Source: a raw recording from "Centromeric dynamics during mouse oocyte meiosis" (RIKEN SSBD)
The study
Confocal time-lapses of mouse oocytes in meiosis, on SUMO, PIAS ligases, Sgo2 and PP2A at centromeres, and on centromeric cohesion.

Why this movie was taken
It is one of a set of eight recordings, four with a fusion whose Rec8 fragment is, by its name, cleavable (Rec8f) and four with a non-cleavable version (Rec8f(nc)), presumably for comparison. This oocyte expresses the cleavable version, mNeonGreen-PIAS(dn)-Rec8f-CENP-C, which tethers dominant-negative PIAS to kinetochores. Left panel: fluorescence, maximum projection of 10 planes 2.6 µm apart; green is mNeonGreen on the fusion, magenta is H2B-mCherry (chromosomes). Right panel: transmitted light, middle plane only. 145 frames, about 5.58 min apart, 0 to 803.1 min; 0.119 µm per pixel, 30 µm field. The stage at the first frame and any treatment times are not recorded. Jumps of the whole field are probably the microscope re-centring on the chromosomes. Images are smoothed, gamma 0.8, with one fixed contrast per channel for this movie, so a weak channel can show mostly background; bleaching is uncorrected. One frame is missing and black. Nobody chose this recording for what it shows.

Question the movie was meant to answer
Where and when is the green fusion seen relative to the chromosomes, and how do the chromosomes behave over the recording?

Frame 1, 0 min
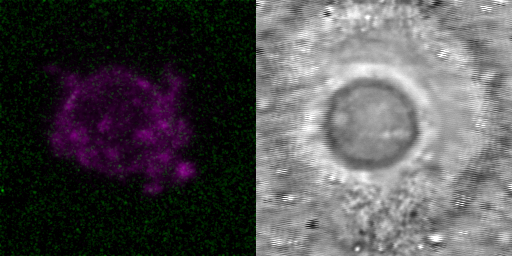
This is a fully grown mouse oocyte still arrested in prophase I. The large, smooth sphere in transmitted light, about 11 µm across, is best read as the compact nucleolus of an intact germinal vesicle, and a faint arc well outside it probably marks the nuclear envelope. H2B-mCherry shows the chromatin wrapped around that nucleolus, with denser clumps that are probably heterochromatin and a few strands reaching into the nucleoplasm. This resembles the surrounded-nucleolus arrangement, which in other work goes with transcriptional silence and readiness to resume meiosis.

Normally, Cdk1 activation then breaks down the envelope, the chromatin condenses into 20 bivalents, and a spindle aligns them. Rec8 cohesin along the arms holds homologues together until separase cleaves it at anaphase I, while Sgo2-PP2A protects centromeric Rec8, keeping sister chromatids paired until meiosis II.

Here CENP-C should carry dominant-negative PIAS to kinetochores, probably to block local SUMO ligation. The Rec8 linker probably lets separase cut the PIAS portion away at anaphase I, though whether mNeonGreen leaves with it depends on the fusion's order.

For now, mNeonGreen shows no centromeric foci. The green signal is very weak everywhere but lower in the germinal vesicle than in the surrounding cytoplasm. The fusion may therefore be held outside the nucleus, although autofluorescent cytoplasm around a scarce or not yet made fusion would look the same.

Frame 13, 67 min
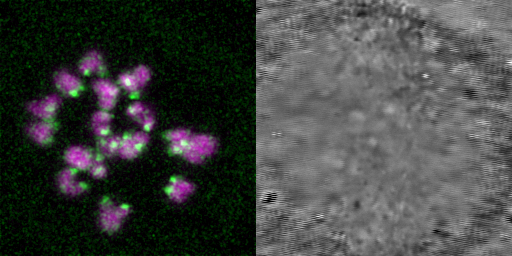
The oocyte has resumed meiosis and entered prometaphase I. The germinal vesicle outline and a full-sized, though fading, nucleolus were still there at 17 min; by 22 min the outline had gone and the nucleolus had shrunk to a remnant about 3 µm across, which later disappeared. Cdk1 activation probably drives this. Breakdown came so early that the oocyte was probably already leaving arrest at the first frame.

H2B-mCherry shows chromatin compacting from a tangled mass into separate, stubby bodies, most likely bivalents, though overlap prevents counting all 20. They then spread apart, mainly between 45 and 67 min, into a loose ring with some still inside.

The fusion reaches the chromosomes as the envelope goes: weak speckle lies on the chromatin at 22 min, definite foci at 28 min, and full brightness is reached by about 45 min. Foci sit mostly at chromosome ends, as expected for telocentric mouse centromeres, so CENP-C targeting appears to work. A fainter coat also covers the chromosome bodies, strongest around 50 min, perhaps excess fusion bound loosely to chromatin. The timing favours envelope loss admitting fusion made in the cytoplasm; in other oocytes of this set, breaking down later, foci likewise appear only at that stage. Many foci on outer bivalents face inward, possibly pulled by unseen central microtubules.

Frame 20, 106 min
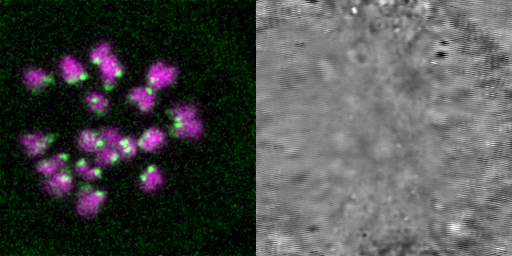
The oocyte is still in early prometaphase I: its bivalents are being rearranged but not yet aligned. They shuffle locally, mostly before 95 min, and after that many hold nearly the same relative positions. The outer bivalents keep a rough ring, and H2B-mCherry shows many as plumper, better separated bodies, consistent with continuing condensation.

Foci of the fusion persist at chromosome ends without clear overall gain or loss, so centromeric targeting looks stable. The fainter signal over the chromosome bodies falls by about a quarter meanwhile, so the fusion becomes more sharply centromeric, probably as a loosely bound excess leaves the arms. Many outer bivalents still point their foci inward, arms outward. In other mouse oocytes, chromosomes ride on the surface of a microtubule ball, with arms pushed outward, before forming a prometaphase belt; this layout fits that. The bivalents I described as inside the ring may therefore lie above or below such a ball, flattened by projection.

One isolated bivalent keeps two foci together on its inward side. If they mark the two homologues, it is probably not yet bi-oriented and stretched between opposite poles.

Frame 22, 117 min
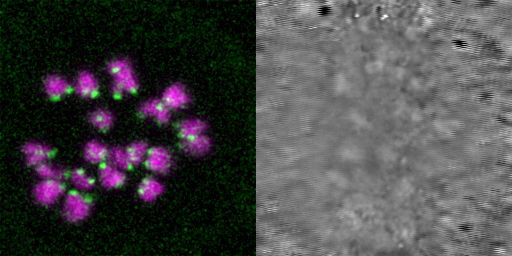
The oocyte remains in prometaphase I, and its bivalents turn and jostle without gathering into a plate. Several change orientation between neighbouring time points. The bivalent alone inside the ring swings its foci from its middle to one end and back, and a neighbour in the upper arc briefly opens into two lobes, each tipped by a focus, probably its two homologues seen side-on. Such quick reversals suggest that kinetochore-microtubule contacts are still unstable or lateral, though tumbling through the projected depth could look similar.

What passed for one large body at the ring's edge resolves at 112 min into two bivalents, each with foci facing inward, then overlaps again. This shows how projection hides the true count.

Fusion foci stay at chromosome ends, with no sustained gain or loss. Most outer bivalents, including the isolated one, still carry their foci on the inward side, so there is no clear sign of widespread bi-orientation.

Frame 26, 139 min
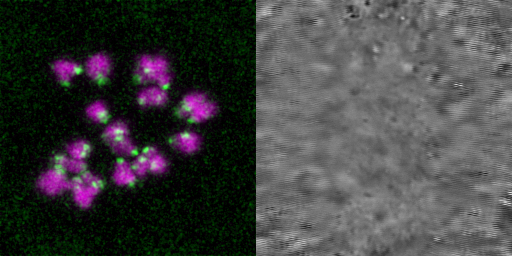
The oocyte is still in prometaphase I, but its bivalents are now changing neighbours, leaving the ring more uneven and clustered. The lone outer bivalent on the lower right joins the one above it by 128 min, and the two overlap by 134 min. The pair on the right side opens by 123 min, then its upper member moves in among the upper-right bivalents. Another leaves the inner group for the lower-left cluster by 139 min. Kinetochore motors or changing microtubule contacts probably drive this, although overlap in depth exaggerates the clustering.

A few inner bivalents now show foci at opposite ends. The clearest is a slender one at 128 min, and one just beside it keeps this layout through 139 min. These may be homologues pulled apart in early bi-orientation, but most outer bivalents still face their foci inward and no plate has formed.

Fusion foci persist at chromosome ends without a sustained change, so centromeric targeting remains stable through this reshuffling.

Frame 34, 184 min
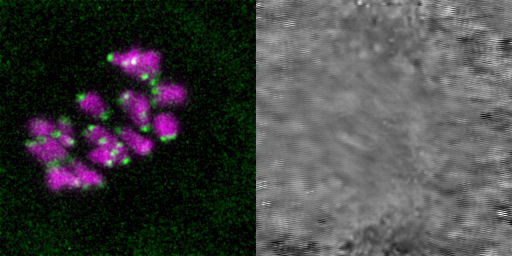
The oocyte is progressing from early to late prometaphase I: a bipolar spindle axis is probably emerging, and many bivalents are coming under tension along it. At 145 min the bivalents still form an open ring with mostly inward-facing foci. By 162 to 167 min they have closed into a slanted band, and several have become slender, with fusion foci at opposite ends. These stretched bivalents lie roughly parallel to one another and across the band, as expected if homologous kinetochores are pulled toward opposite poles. Faint striations along the same direction in transmitted light around 178 min may be spindle fibres.

Bi-orientation is incomplete. The band loosens again by 178 to 184 min, and at 184 min one rounded bivalent on the band's edge carries both visible foci on one side, so it may still be attached to one pole or be tilted in depth. The tethered PIAS fusion remains at chromosome ends without clear gain or loss and evidently does not prevent this stretching.

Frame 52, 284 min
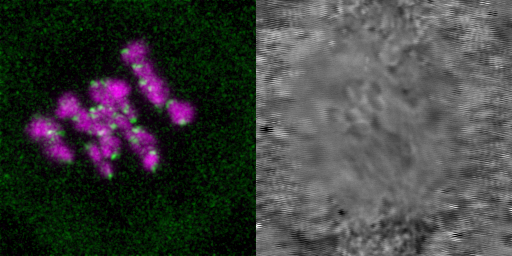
The oocyte remains in prometaphase I: its bipolar spindle is stretching more bivalents, but has not settled them into a tight metaphase plate. The rounded edge bivalent seen at 184 min moves away from the band and sits alone from 195 to 206 min, with its visible focus facing back toward the others. By 212 min it touches its neighbours again, so it probably rejoined them, perhaps after an unstable attachment was corrected.

From 218 to 268 min one slender bivalent at the band's edge keeps two lobes, a waist, and foci at its outer ends. This is strong evidence for sustained bi-orientation, with its homologues presumably still linked by a chiasma and arm cohesion. Neighbours and the striations in transmitted light follow the same axis, strengthening the earlier spindle reading.

The band looks most orderly around 234 to 251 min, then spreads again. By 284 min several bivalents lie end to end along the axis beside a crowded centre, showing incomplete congression rather than anaphase. Fusion foci remain on the chromosomes but dim by roughly a quarter to a third, while H2B stays steady and diffuse cytoplasmic mNeonGreen rises. Bleaching of a stably bound kinetochore pool could explain this, since CENP-C barely exchanges in mitotic chicken cells (PMC8942963), with new synthesis filling the cytoplasm; loss of bound fusion is the alternative.

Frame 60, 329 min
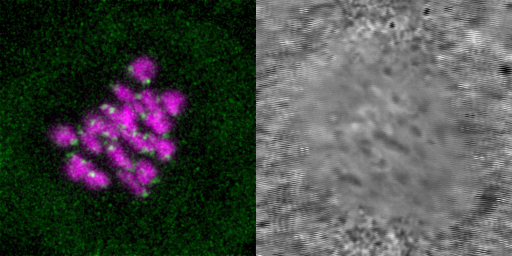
The oocyte stays in late prometaphase I: its spindle gathers the bivalents into a more compact band but cannot keep the outermost ones in it. The bivalents that lay end to end draw in beside their neighbours between 290 and 301 min, and by 307 min many slender bivalents lie parallel across the band, as expected under bipolar tension. Their shared axis turns by perhaps 20 degrees, and the transmitted-light striations finish along it, so the spindle or the whole oocyte probably rotated.

From 312 min a rounded bivalent sits apart at one end of the band. At the other end, by 323 min, a second separates from a two-lobed body, probably two overlapping bivalents. Both carry foci toward the group, suggesting weak or one-sided attachment, although tilt could mimic this. Nothing indicates anaphase.

Fusion foci remain on the chromosomes. They flicker between time points, looking brighter at 307 and 323 min, but hold near their level at 284 min, about a third below early prometaphase, so the earlier dimming is lasting. Diffuse cytoplasmic signal keeps rising, so the oocyte is probably still making the fusion.

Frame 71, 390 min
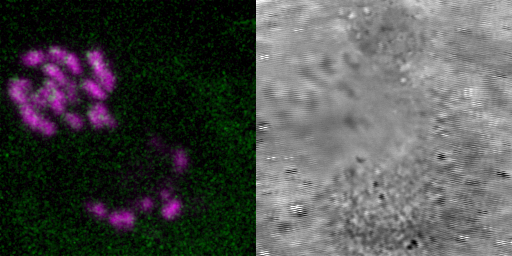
The oocyte has entered anaphase I: separase has probably cut arm cohesin, letting homologues part. Until 379 min bivalents stayed in a loose band. The outlier at one end rejoined by 340 min, but the rounded one at the other still protruded, with two foci around its group-facing side, as if poorly aligned. No tight plate was seen, so the checkpoint apparently tolerated imperfect alignment; in mouse oocytes the first division is unaffected by rare misaligned bivalents (PMC3898714).

Separation had probably begun by 385 min. In one interval the band lengthens along the spindle axis from about 14 to 21 µm and opens into many separate, slender bodies. By 390 min two chromosome sets lie roughly 15 µm apart along that axis, so segregation took at most 11 min. One set is a compact cluster of many bodies; the other shows only a few dim ones, probably because much of it is outside the imaged depth, so unequal segregation cannot be judged.

The fusion foci dim from 385 min, and at 390 min only weak, blurred ones remain on the better-focused set. With mNeonGreen named ahead of Rec8, separase releasing the PIAS portion is possible. Defocus as the sets move contributes, and foci also dim around anaphase I in oocytes with the non-cleavable fusion, so the fall does not show cleavage.

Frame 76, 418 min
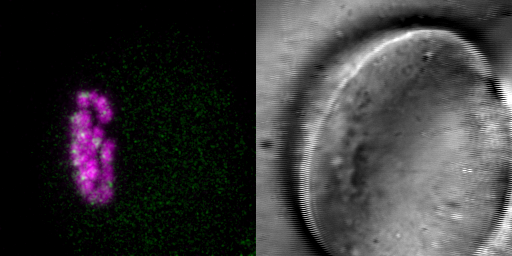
The oocyte has finished segregating its homologues and is probably extruding its first polar body. By 396 min both chromosome sets appear as clusters of many bodies, about 21 µm apart, with no obvious laggard between them, so the few dim bodies seen earlier reflected depth, not gross imbalance. At 402 min fibres fan from a bright bar midway between the sets, probably the bundled central spindle that guides the cleavage furrow.

The imaging then follows one set as the other leaves view. By 418 min this set lies near the far cortex of a rounded lobe about 24 µm wide, much smaller than a whole oocyte, so this is probably the polar body. The set turns from a broad ring to an edge-on plate, its chromosomes still condensed.

Fusion foci persist on this well-focused set, several along its cortex-facing edge, as expected if kinetochores led poleward. They are weaker than before anaphase, so defocus is not the whole story, but a good part of the fusion clearly stays on. Oocytes with the non-cleavable fusion also carry only dim foci at this stage, so the weakening cannot be credited to separase.

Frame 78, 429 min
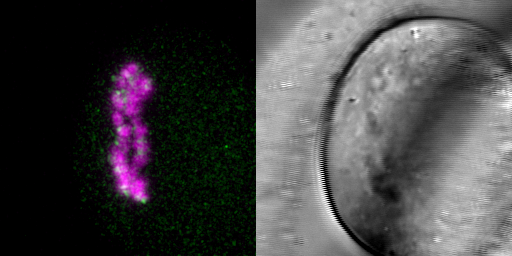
The segregated homologue set is still condensed and is probably settling into a telophase arrangement, with no sign of a nucleus forming. This is expected because mouse oocytes normally pass from meiosis I to II without interphase. The plate lengthens from about 14 µm at 418 and 424 min to about 17 µm at 429 min. Its halves seem joined only by a narrow neck at 424 min, but by 429 min two parallel strands enclose a gap, so this is probably a tilted ring rather than a splitting group. Spreading and tilt could both contribute to the lengthening.

The set now lies about 5 µm from the cortex, much as at 418 min as far as the blurred outline then allowed. The lobe is about 24 by 29 µm, large for a polar body, and no completed furrow is visible, so that identity stays tentative.

Fusion foci persist, looking slightly clearer as the set turns edge-on and its kinetochores overlap in projection, so this need not mean fresh loading. The faint diffuse signal in the lobe may be unbound fusion or released fragment.

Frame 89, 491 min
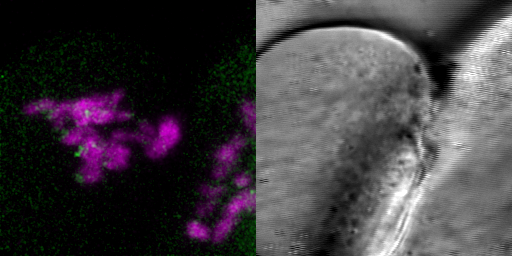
The divided oocyte's segregated homologues are losing their telophase ring and becoming disordered. The edge-on ring opens by 441 min. By 452 to 457 min separate, still condensed chromosomes lie on its side away from the cortex, and by 491 min the set is an irregular cluster. The anaphase spindle is probably disassembling or being rebuilt for meiosis II, and no nucleus forms.

A boundary now separates this lobe from a second cell containing another condensed set, about 18 µm away at 491 min. This is most likely the sister set, so cytokinesis is at least well advanced, but the lobe looks large for a polar body.

A faint chromatin body appears toward this boundary at 468 min. At 480 min a thin strand joins a body there to the lobe's set; by 491 min the link is blurred. Chromatin may be caught in the closing furrow or pulled by remnant microtubules, so my earlier view of no laggard needs caution.

Fusion foci persist at a steady level to about 468 min, then look dimmer through 491 min. The imaged volume is moving toward the second cell at that time, so a change of focus probably explains the fall better than loss from centromeres.

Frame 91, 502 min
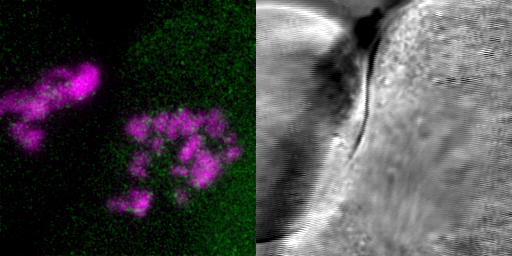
The divided oocyte is separating its two products more cleanly, and the sister set in the larger cell is probably entering prometaphase II. A sharp cleft now runs between the cells. The first lobe curves closed at about 28 µm, while the other cell continues beyond the field, so the lobe is most likely an unusually large first polar body.

In the larger cell, H2B-mCherry resolves many condensed bodies in an open ring about 13 µm across, probably paired sister chromatids gathering around a new spindle. Faint striations beside them in transmitted light at 502 min could be its fibres.

The body near the boundary at 491 min lies on the lobe's side and joins its elongated cluster by 496 to 502 min. No strand crosses to the sister set, which weakens my worry about trapped chromatin.

Only weak, scattered fusion signal remains on either set, well below metaphase I foci. Diffuse signal is stronger in the larger cell, perhaps unbound fusion or cleaved fragment, though depth may contribute.

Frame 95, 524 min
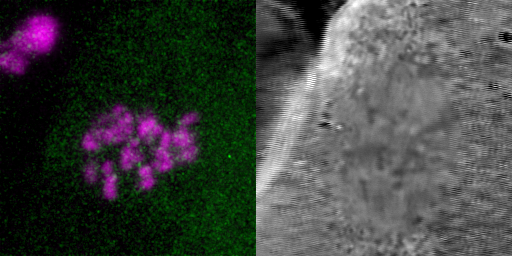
The larger cell is building a bipolar meiosis II spindle and drawing most of its chromosomes toward the middle of it, so it is now in prometaphase II. The open ring seen at 502 min closes by 513 min into a broad band, still about 13 µm wide and loose at 524 min. In transmitted light, a granule-poor, faintly striated zone about 20 µm long spans this band by 524 min. It is probably the spindle, lying roughly alongside the boundary with the polar body.

Congression is uneven. The two bodies overlapping at the ring's edge separate by 508 min and trail toward one presumed pole. One probably rejoins, while the other is still about 12 µm from the group's centre at 513 min and then disappears, so it either rejoined or left the imaged field.

Some bodies look two-lobed, consistent with paired sister chromatids, but pairing cannot be confirmed. The fusion shows no clear return to kinetochores; mainly diffuse cytoplasmic signal remains.

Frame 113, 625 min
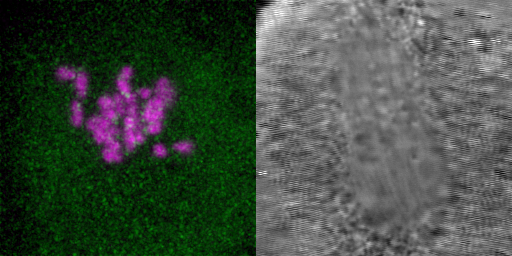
The oocyte now has a well-formed bipolar meiosis II spindle but still fails to hold its chromosomes on a metaphase plate. The granule-poor barrel lengthens to about 23 µm by 625 min, with lengthwise fibres clearest in one half. Most chromosomes stay near its middle, yet different ones keep escaping toward both ends. At 591 min the farthest stragglers are about 19 µm apart, near the presumed poles; the group is less stretched at 608 min, then a file of three and two small bodies lie outside it at 625 min. With the bulk still central, this is not anaphase II.

Many stragglers are probably single chromatids, which cannot bi-orient. A typical isolated one carries about 3% of this set's H2B signal, nearer the 2.5% expected for one of 40 chromatids than the 5% for one of 20 sister pairs; isolated bivalents earlier gave the expected 5%. Out-of-focus stragglers could read low, so this is support, not proof. Dominant-negative PIAS could have weakened cohesion protection, but unstable attachment alone could also scatter chromosomes.

Weak fusion foci persist, one at a chromosome tip and several within the mass, with no clear gain and well below metaphase I levels. Diffuse cytoplasmic signal about doubles by 574 min, suggesting continued synthesis, although a deeper focal level could add to it.

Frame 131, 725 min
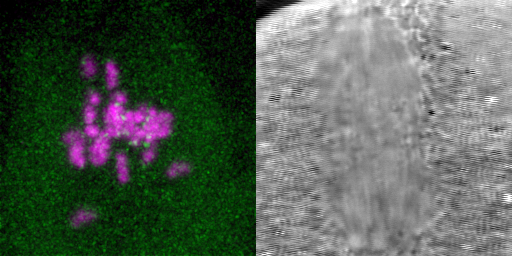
The oocyte keeps its bipolar meiosis II spindle, but its chromosomes cycle between a near-plate and scatter instead of settling at metaphase II. At 675 min four bodies trail toward one pole and others hang off the opposite side. Most chromosomes are gathered again by 692 min, and at 708 min the bulk forms its tidiest band, about 12 µm wide, with one outlier about 14 µm from its centre and a nearer one on the opposite side. By 725 min slender bodies again lie toward both poles, up to about 18 µm apart. The spindle now spans roughly 27 µm.

Several stragglers, notably at 641 and 675 min, carry a fusion focus at their poleward tip, as if kinetochores lead them along microtubules. Repeated excursions led by one centromere suit single chromatids or one-sided attachments. Isolated stragglers still carry only about 3% of the set's H2B signal, so premature sister separation remains the more plausible reading, though still unproven. The bulk stays central, so this is not normal anaphase II.

Weak fusion foci persist at nearly the same level throughout, against a diffuse cytoplasmic signal that is also roughly steady, so there is no clear reloading of centromeres.

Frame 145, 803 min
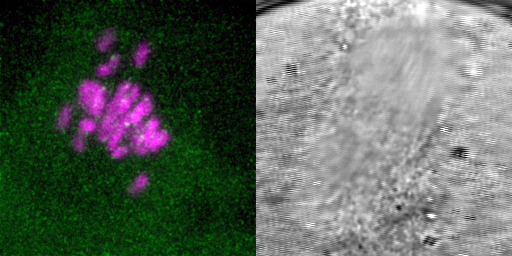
The oocyte ends the recording still in meiosis II, with a long bipolar spindle that repeatedly loses chromosomes from its equator. At 736 min most chromosomes form a band about 13 µm wide, with only a few stragglers. By 764 min some lie toward both poles, about 16 µm apart. From 775 min most strays are on the cortex-facing side, about seven of them at first. The bulk stays central, and at 803 min many slender chromosomes lie parallel to the spindle axis, so some are probably bi-oriented. This is neither normal metaphase II arrest nor anaphase II.

The spindle stays about 28 µm long until 792 min but turns oblique, with one end near the cortex; by 803 min its other half fades, probably tilting out of focus.

Many strays are single rods, some led by a fusion focus, as at 753 min. Their small share of the H2B signal, still about 3% each, keeps prematurely separated chromatids the favoured explanation, but attachment errors could add to the scatter. A similar scatter appears in an oocyte with the non-cleavable fusion, so it is not peculiar to the cleavable one. Weak foci persist without clear gain or loss.

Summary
The oocyte began in prophase I with chromatin around its nucleolus, and its germinal vesicle broke down between 17 and 22 min. The chromatin condensed into bivalents, and the fusion appeared as definite foci, mostly at chromosome ends, from 28 min, with a fainter coat over the chromosome bodies that later waned. Bivalents formed a loose ring with mostly inward-facing foci. From about 162 min, a bipolar spindle probably stretched many bivalents, with foci at opposite ends, while arm cohesion presumably held homologues together. No lasting tight plate formed, and the foci dimmed gradually from about 180 min.

Homologues began to part by about 385 min and were in two sets by 390 min, presumably because separase cut cohesin, and the foci dimmed further. A cleft divided the cell by about 491 to 502 min, leaving what is probably an unusually large polar body. Chromosomes stayed condensed, with no nucleus forming. The larger cell built a meiosis II spindle by 524 min, which reached about 28 µm. Through 803 min it repeatedly gathered and lost chromosomes, neither holding a metaphase II plate nor entering normal anaphase II.

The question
The movie answers this partly. For location and timing, it is fairly clear: the fusion shows no foci up to 17 min, when the nucleus is dimmer than the cytoplasm, then marks chromosome ends, the expected centromeres, from 28 min onward. Focus contrast is highest at about 45 to 150 min (see 139 min), falls by roughly 40% before anaphase, and is lower again at 390 min and on both sets at 502 min. Weak foci remain at 803 min without clear regain. The fall at anaphase fits separase release, but two oocytes with the non-cleavable fusion show similarly dim foci after anaphase, so cleavage is not shown.

Chromosome behaviour is clear in outline: condensation, loose congression, homologue segregation, then persistent scatter in meiosis II. Projection and overlap prevent full chromosome counts. One oocyte, without a PIAS-free control, cannot attribute the scatter to dominant-negative PIAS.

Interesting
1. Meiosis II chromosomes scatter while the bulk stays central (591 to 803 min), with some single rods led by a fusion focus. Isolated stragglers carry about 3% of the set's H2B, nearer a single chromatid (2.5%) than a sister pair (5%), so sisters have probably separated early. An oocyte with the non-cleavable fusion scatters too. The scatter is clear; its cause is uncertain. Chromosome spreads with centromere and Rec8 staining, compared with PIAS-free fusions, would test this.

2. Anaphase I began although a rounded bivalent still protruded at 379 min. In mouse oocytes the first division is unaffected by rare misaligned bivalents (PMC3898714), so this need not mean that the fusion weakened the checkpoint. The misalignment is fairly sure; the checkpoint reading is tentative. Mad2 imaging and checkpoint inhibition, with controls, would help.

3. Diffuse cytoplasmic mNeonGreen roughly doubles between 139 and 373 min, before anaphase, while the foci dim, and about doubles again in the larger cell between 524 and 574 min. The first rise cannot be fragment released at anaphase, and so few kinetochores could hardly supply the second, so ongoing synthesis is more likely. Bleaching of a slowly exchanging bound pool could explain the dimming foci. Confidence is moderate for the first rise and low for the second, because focal depth changed. Blocking translation, or photoconverting the fusion beforehand, would test this.

